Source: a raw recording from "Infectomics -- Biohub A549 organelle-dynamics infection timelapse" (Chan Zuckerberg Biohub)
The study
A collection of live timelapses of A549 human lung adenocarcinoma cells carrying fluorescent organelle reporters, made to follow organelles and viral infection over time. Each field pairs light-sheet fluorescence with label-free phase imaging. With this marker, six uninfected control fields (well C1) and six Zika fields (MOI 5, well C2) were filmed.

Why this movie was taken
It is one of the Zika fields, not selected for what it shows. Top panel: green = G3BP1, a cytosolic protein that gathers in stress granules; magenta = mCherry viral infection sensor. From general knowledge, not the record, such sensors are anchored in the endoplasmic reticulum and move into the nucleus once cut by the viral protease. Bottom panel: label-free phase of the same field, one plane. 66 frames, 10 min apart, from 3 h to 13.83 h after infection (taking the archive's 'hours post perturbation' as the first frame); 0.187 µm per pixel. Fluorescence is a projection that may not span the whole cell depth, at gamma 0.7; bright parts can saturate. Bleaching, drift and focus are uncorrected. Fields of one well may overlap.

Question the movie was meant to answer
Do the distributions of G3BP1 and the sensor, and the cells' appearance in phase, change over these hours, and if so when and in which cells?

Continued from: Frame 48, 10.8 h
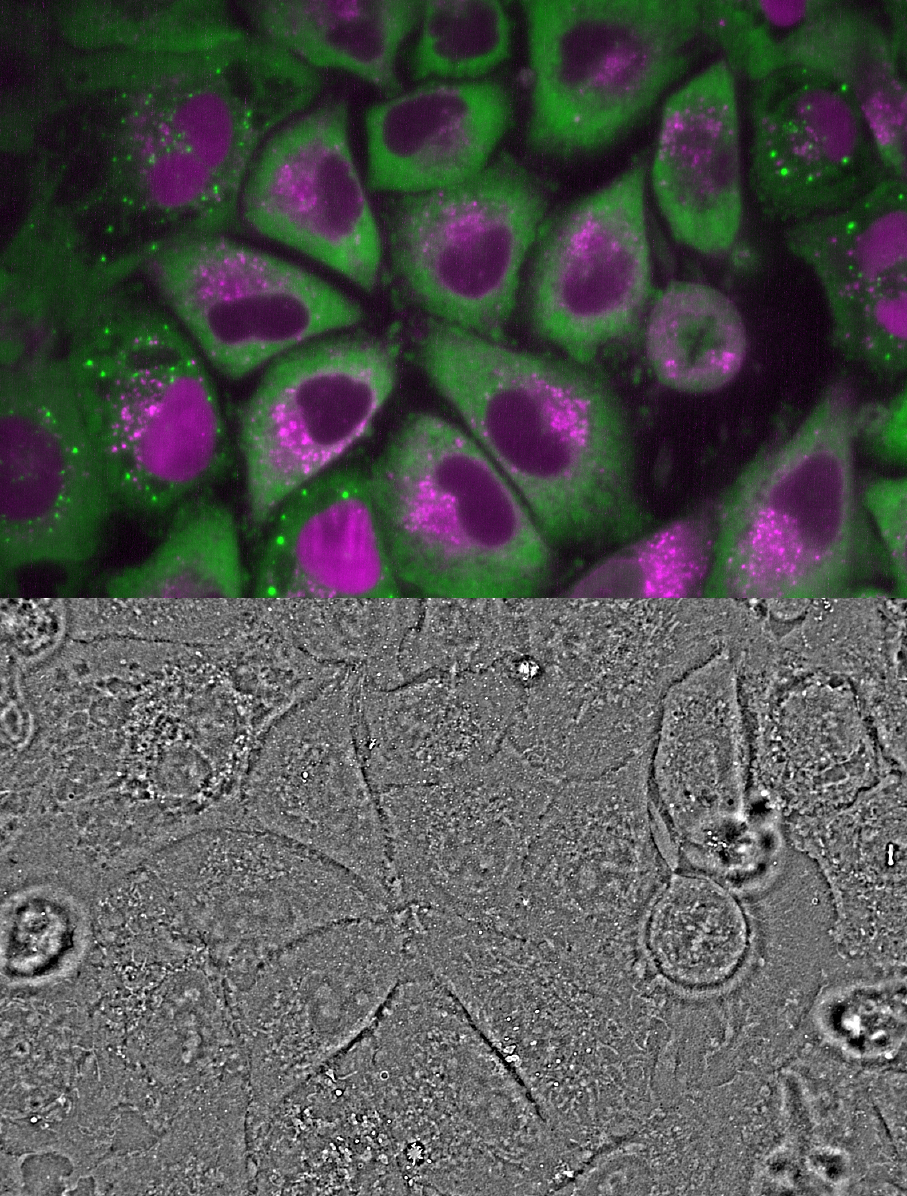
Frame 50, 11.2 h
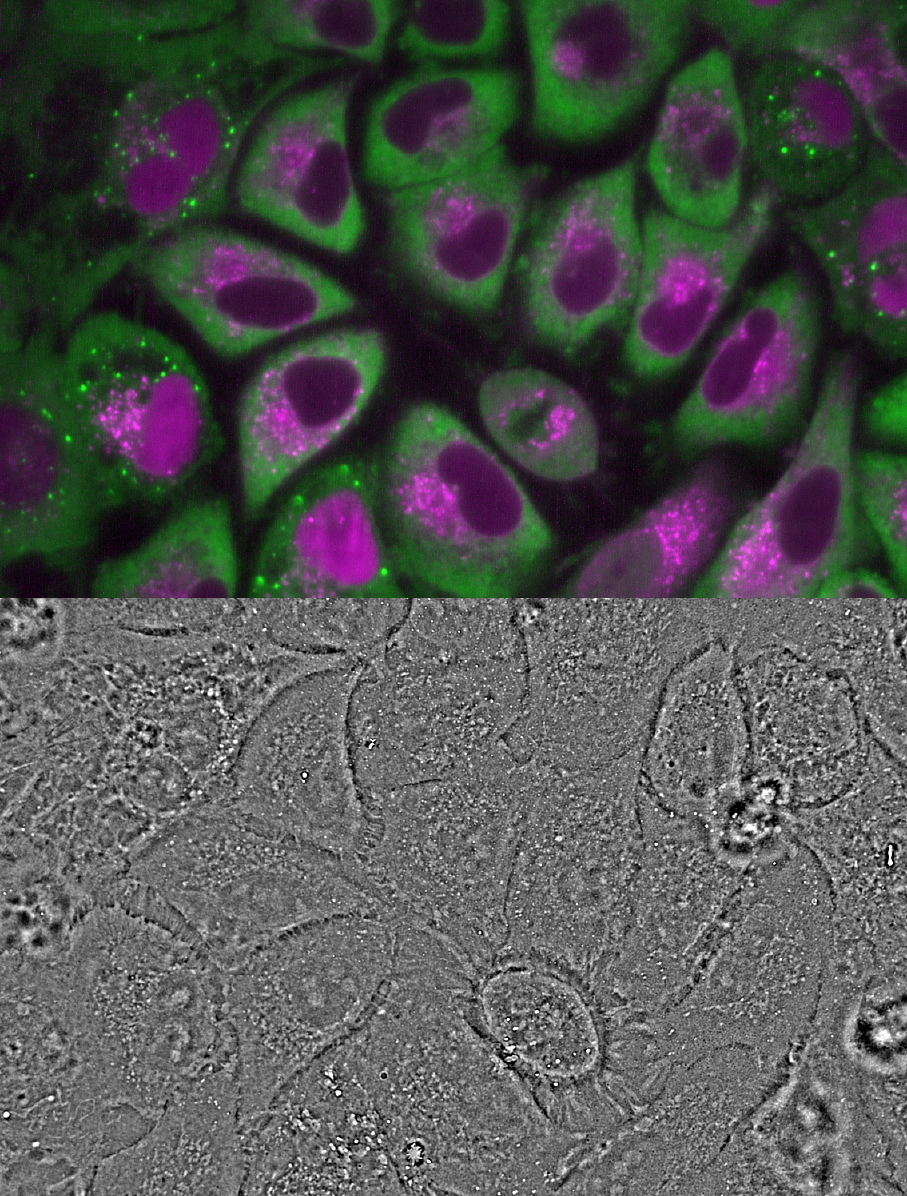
The low-sensor population keeps dividing around the arrested infected cells. The cell that was spherical at 10.8 h is two daughters by 11.0 h, and by 11.2 h both have spread into the gap it vacated. Their nuclei, already excluding G3BP1, enlarge as expected after envelope resealing and renewed import. Each daughter carries a substantial group of sensor puncta, consistent with the two mitotic clusters being shared out, a more even inheritance than earlier.

The large neighbouring cell follows. Still spread with an intact nucleus at 11.0 h, it has contracted to a lens shape by 11.2 h, with G3BP1 around a dark irregular band, probably condensed chromosomes. Thin radiating strands in phase are probably retraction fibres, which keep a rounding cell tethered to its former footprint and, in other cells, help orient the spindle. Its puncta lie mostly on one side.

The sensor-positive cells survive with granules. In the vacuolated cell these are somewhat fewer but individually brighter than at 10.5 h, which fits small granules fusing or growing rather than dissolving.

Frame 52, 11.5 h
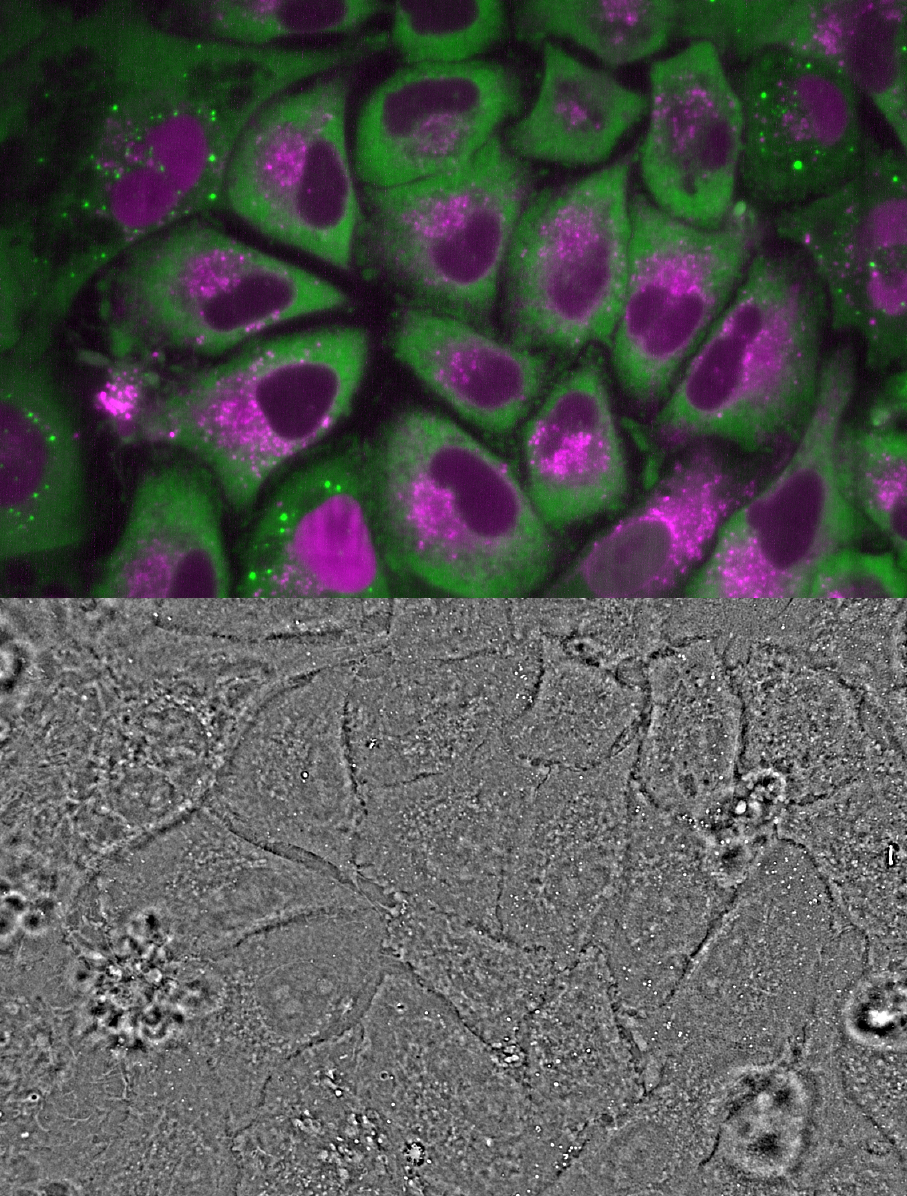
Infection and proliferation keep parting ways: another sensor-positive cell dies while two low-sensor cells complete division. The puncta-rich cell keeps its attached shape, granules and filled nucleus at 11.2 h. By 11.3 h it has become a cluster of refractile blebs with compacted sensor puncta and no distinct nucleus, most consistent with apoptosis. Nuclear sensor had been building for about five hours and granules were present in the last frame before collapse, so here arrest had not visibly resolved before death. Its sister, the lower-edge lobed cell, survives with granules, so shared origin does not fix the time of death. By 11.5 h the neighbouring low-sensor cell spreads toward the remnant.

The lens-shaped cell has divided by 11.3 h, confirming mitosis; both daughters re-spread and exclude G3BP1 from their nuclei again, and the lower one inherits most puncta. A large upper-row cell, still in interphase at 11.2 h, contracts around a dark centre by 11.3 h with retraction fibres beneath it, and two daughters occupy its place by 11.5 h. The vacuolated cell also survives with granules.

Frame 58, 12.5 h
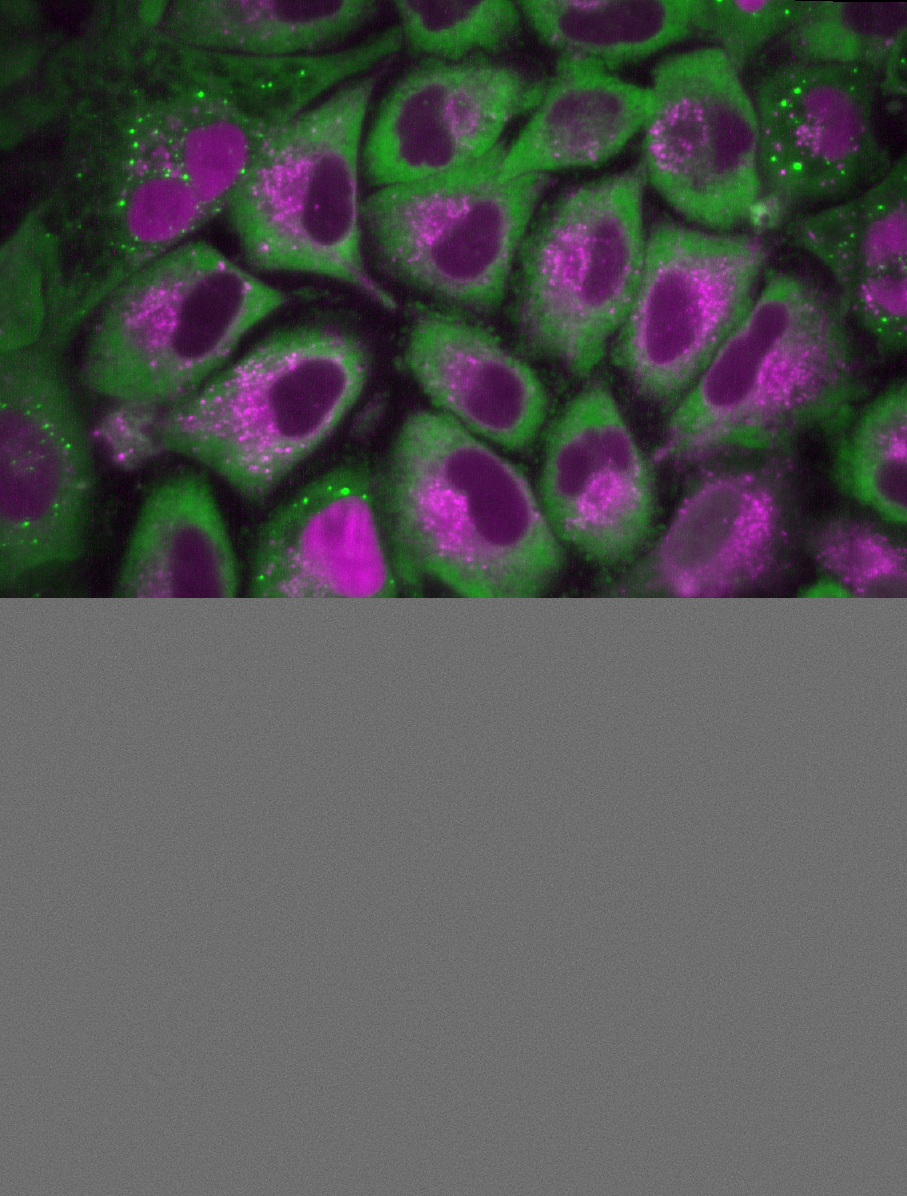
No new death or division is visible this hour, so the infected cells hold in arrest while the living sheet rearranges and earlier deaths run down. The vacuolated cell keeps both sensor-filled nuclei, and its G3BP1 granules crowd around them, brighter in total by 12.5 h than at any earlier time. The sensor-filled lobed cell at the lower edge also survives, with fewer granules.

The puncta-rich cell's remnant sends out thin projections from 11.7 to 12.2 h, resembling the apoptopodia described in other apoptotic cells. It contracts to a compact refractile body by 12.3 h, while its sensor signal fades, perhaps through proteolysis or focus. The older remnant beside the compact upper-row cell, which had lost its G3BP1 signal by 10.8 h, shows it again from 11.8 to 12.3 h. Its earlier fading was therefore largely a change of depth, and it has not fully leaked or degraded its protein.

A strongly G3BP1-expressing cell beside a weakly expressing one withdraws beyond the field. Its nucleus leads and its tail thins to a strand at 12.2 h before disappearing, as in rear retraction; the weak neighbour broadens into the space. At 12.5 h the phase image is blank, an acquisition failure, so refractility cannot be judged then.

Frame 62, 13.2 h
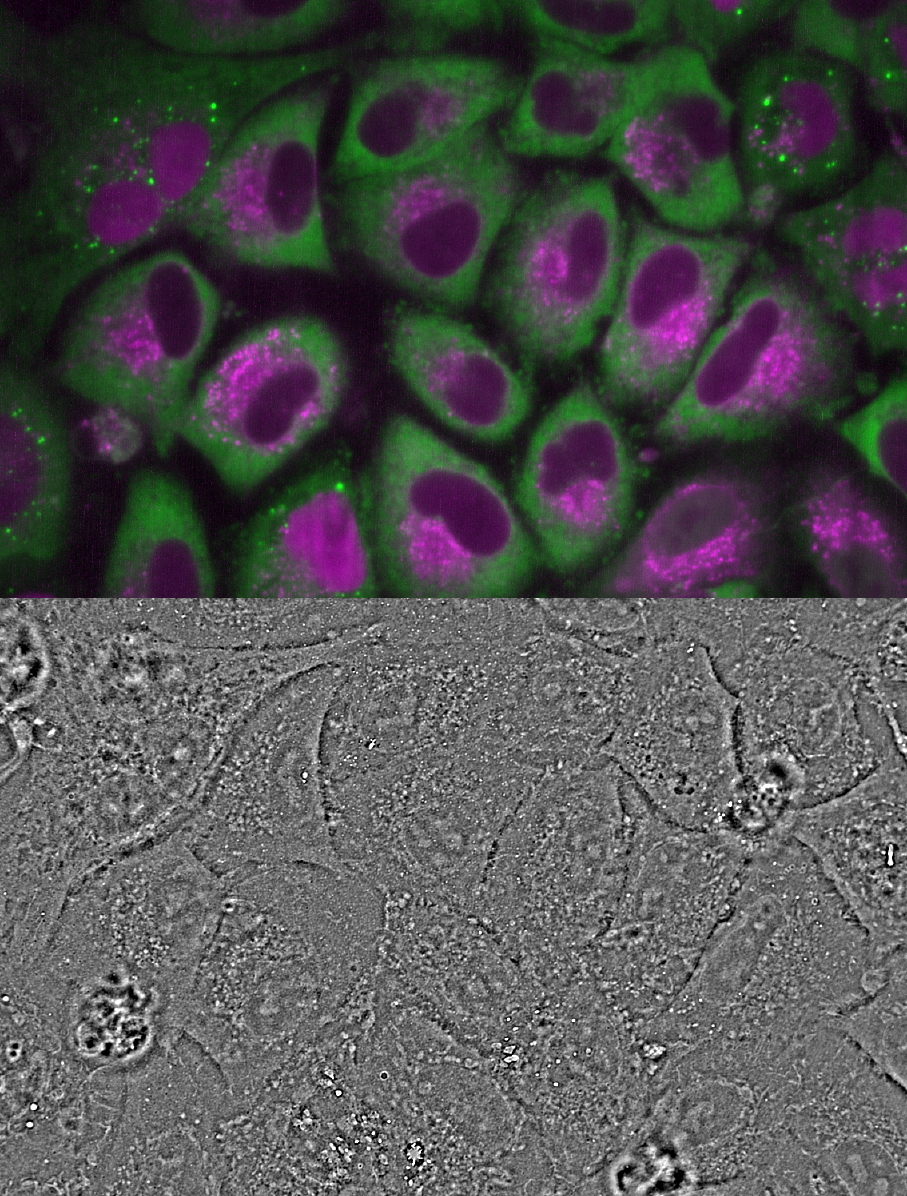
The infected cells remain in arrest, with no new death or division, while low-sensor cells reshape the sheet. The granule-bearing cell in the upper row becomes more compact, and its G3BP1 granules gather beside its sensor-filled nucleus, perhaps through transport and fusion; phase still shows it attached. The vacuolated and lower-edge lobed cells keep their nuclear sensor, but their granules look sparser. Focus probably contributes, because thin cell processes also fade from fluorescence by 12.7 h, so this is not clear evidence that translation recovers.

The puncta-rich low-sensor cell beside the apoptotic remnant shortens to an oval, and its puncta spread further around the nucleus. Phase shows a smooth, curved margin ahead of it, probably a thin lamella, so the gap that looks empty of G3BP1 may largely be covered. Tiny G3BP1 spots fringe the small central cell and its neighbours. Their position at the margins suggests cytosol-filled surface protrusions or retraction-fibre swellings rather than stress granules.

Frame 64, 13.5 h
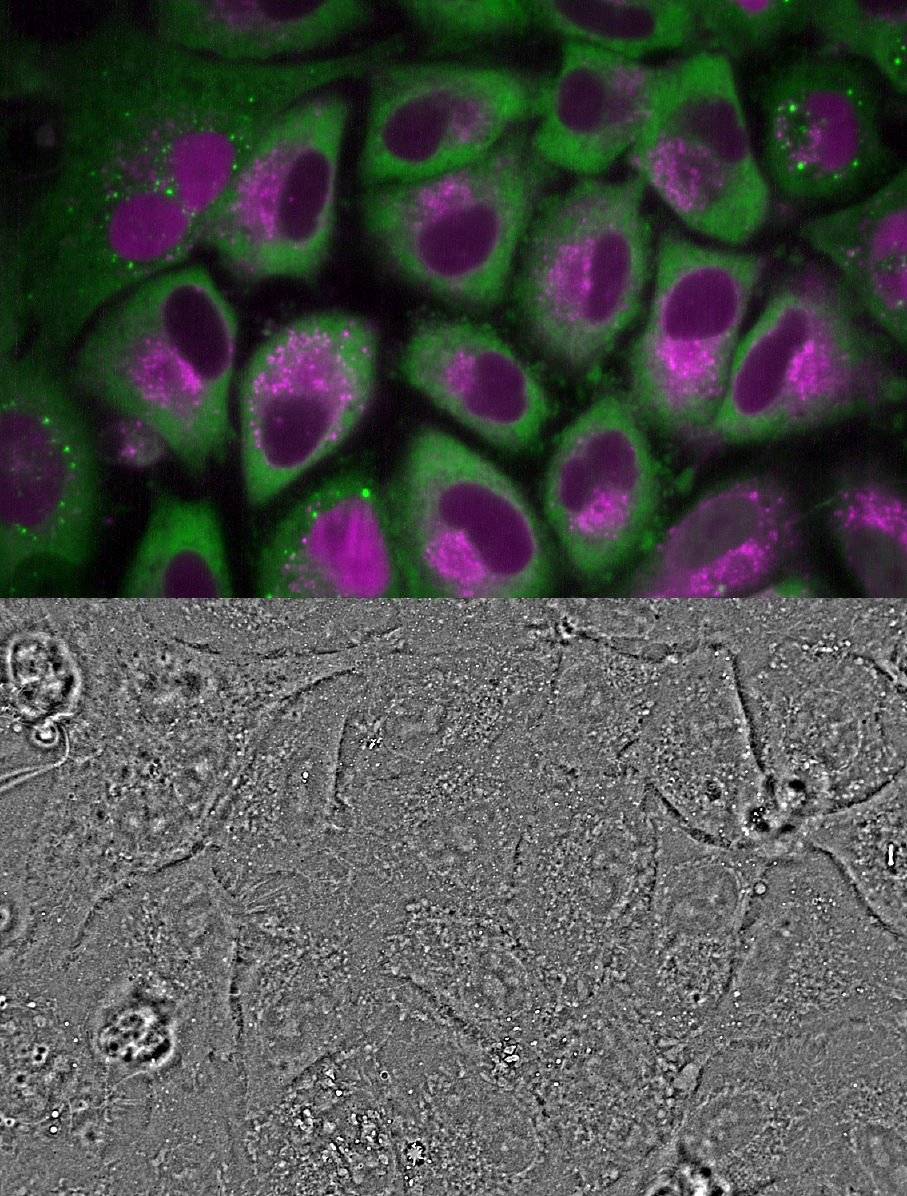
The infected cells remain alive in arrest, with no new death or division, while a low-sensor neighbour repolarises. The puncta-rich cell beside the apoptotic remnant, oval at 13.2 h, lengthens into a teardrop by 13.5 h. Its nucleus shifts toward the tapering end and its sensor puncta collect on the opposite side, as when the centrosome-centred organelles and nucleus take up opposite poles. The curved margin I took for its thin lamella is gone, and fine strands with a new sharp border appear beside it in phase, so it has probably retracted that sheet, leaving retraction fibres.

The strongly G3BP1-expressing cell at the field edge withdraws its pointed tip from view by more than the shared drift, so it is retracting or migrating away.

Sensor-filled nuclei persist, and the compact upper-row cell keeps its granules beside the nucleus. The apoptotic remnant touching that cell shrinks in phase and fades from fluorescence, through breakdown, engulfment or focus. The vacuolated cell's granules hold steady, at about the number and brightness of 13.2 h, so its arrest has not visibly eased.

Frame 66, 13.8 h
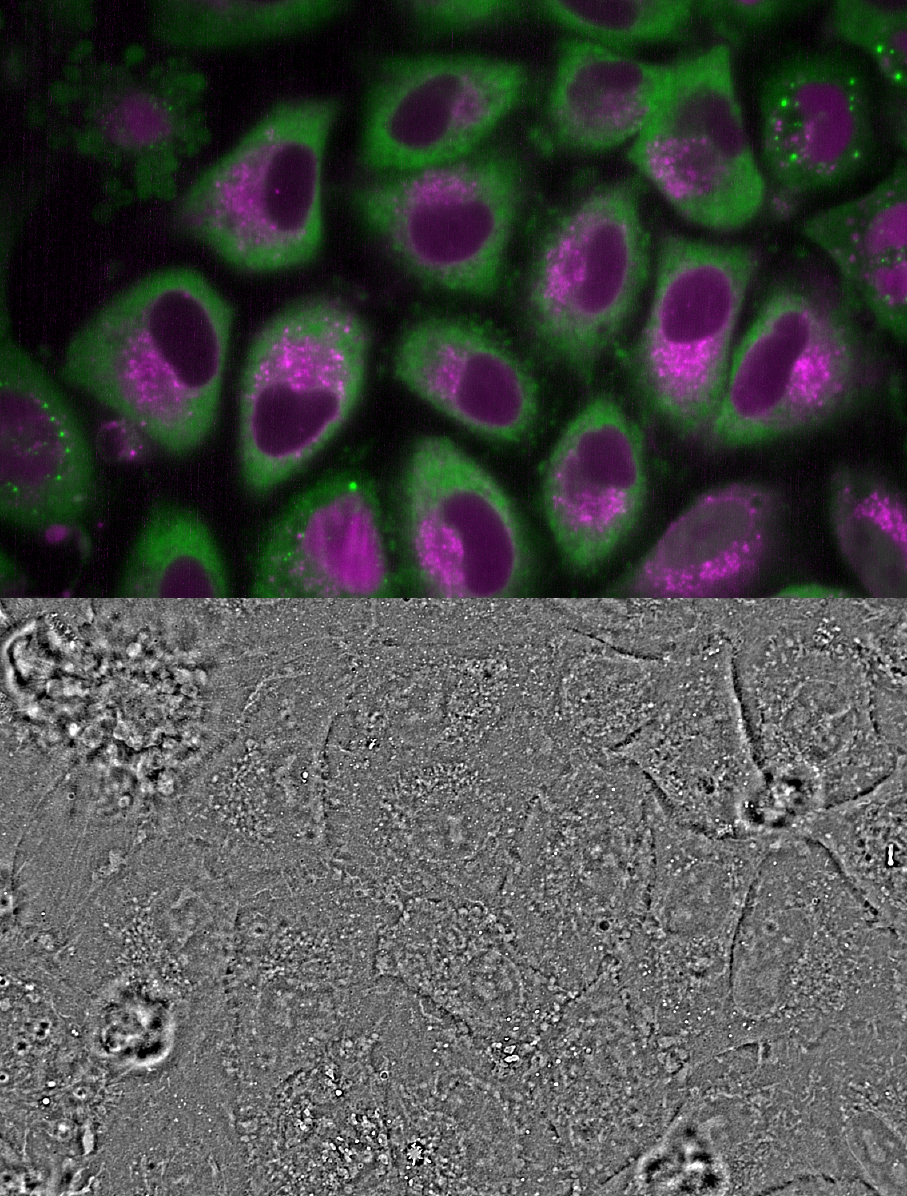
The binucleate vacuolated cell now dies, the latest infected cell to move from arrest to collapse. At 13.7 h it is still broadly spread, with two sensor-filled nuclei and granules around them. By 13.8 h it has contracted away from its neighbours into a rosette of G3BP1-filled blebs, with a single dim sensor mass in place of the two nuclei. Apoptosis is most likely, with caspase-driven cortical contraction; blebs that still hold G3BP1 argue against immediate lysis. Fine strands in phase cross its vacated footprint, probably retraction fibres. Collapse comes about five and a half hours after its nuclear sensor became clear, and its granules had lasted more than three and a half hours, until shortly before death.

The low-sensor neighbours keep their smooth G3BP1 and have not yet filled the space. The compact upper-row cell, the lower-edge lobed cell and the first granule-forming cell survive with sensor-filled nuclei and granules. Across the movie, cleavage usually became visible before granules, but granules did not always precede death.

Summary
Zika makes its polyprotein and copies its RNA at the ER. Viral protease should release the sensor into the nucleus, while translational arrest condenses G3BP1 into stress granules. At 3 h the A549 cells showed neither response. Nuclear sensor began to rise in one weakly expressing cell at about 4.8 h, roughly quadrupling by 8.3 h, and was clear in several cells by 6.7 h. Granules first appeared at 5.8 h in an edge cell whose own nuclear gain was only starting. They then formed in cells already sensor-positive: the second-division daughters and the lower-edge lobed cell by 7.5–8.2 h, the puncta-rich cell by 8.2 h, two upper-row cells by 8.7–9.0 h and the vacuolated cell by 10.0 h. From 8.8 h sensor-positive cells collapsed into blebs, most likely by apoptosis; six died by 13.8 h, while others survived with granules. Low-sensor cells kept G3BP1 smooth. At least nine divisions were seen between 4.0 and 11.5 h, their daughters spreading into vacated space.

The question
Largely answered for timing, less so for cause. All three readouts change in a subset of cells. Nuclear sensor gain becomes clear at 5.8–8.3 h, granules at 5.8–6.0 h and 7.5–10.0 h, and phase-visible blebbing at 8.8, 9.2, 9.8, 10.0, 11.3 and 13.8 h. Cleavage usually became visible before granules, often by an hour or more; in the first granule-forming cell the two began together, and the weakly expressing cell died without clear granules. Low-sensor cells show that the changes are not field-wide. Sampled frames of two uninfected control fields showed no comparable nuclear gain or blebbing collapse, while cells went on dividing; one rounded control cell did form G3BP1 clumps late, so granules alone are not specific. Two other Zika fields of the same well showed nuclear gain and blebbing remnants. This supports infection as the cause, but infection is inferred from the sensor, and focus, drift and the blank phase frame at 12.5 h limit the granule and phase readings. Loss of granules cannot be read as recovered translation, because in other work Zika and dengue repress host translation while suppressing granules (PMC5225315).

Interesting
1. No cell with clear nuclear sensor was seen dividing, while low-sensor cells divided repeatedly. Infection may block cycling, or these neighbours may have escaped infection. The pattern is fairly clear, the cause unknown. Test with a cell-cycle reporter followed by viral RNA staining, compared with the control fields.

2. Both early divisions, at 4.0–4.2 and 4.8–5.0 h, gave sister pairs that turned sensor-positive and then formed granules within about 30–40 minutes of each other. One pair also died about 20 minutes apart, but in the other pair one sister died at 11.3 h while its partner was alive at 13.8 h. Inherited viral load or host state could synchronise the early steps more than death; two pairs could be chance. Test by comparing many sister pairs with unrelated neighbours, with live viral RNA imaging.

3. The first granule-forming cell lost about half its granule signal by 6.3 h but kept granules for eight hours, gained nuclear sensor to about five times its cytosolic level by 7.7 h, and was still attached at 13.8 h. Granules with cleavage are therefore not a quick death sentence, and a cell with little sensor can look negative by eye. Early PKR signalling or an unrelated stress could explain its order. Test with full-depth imaging, a translation reporter, PKR knockout and viral RNA staining.

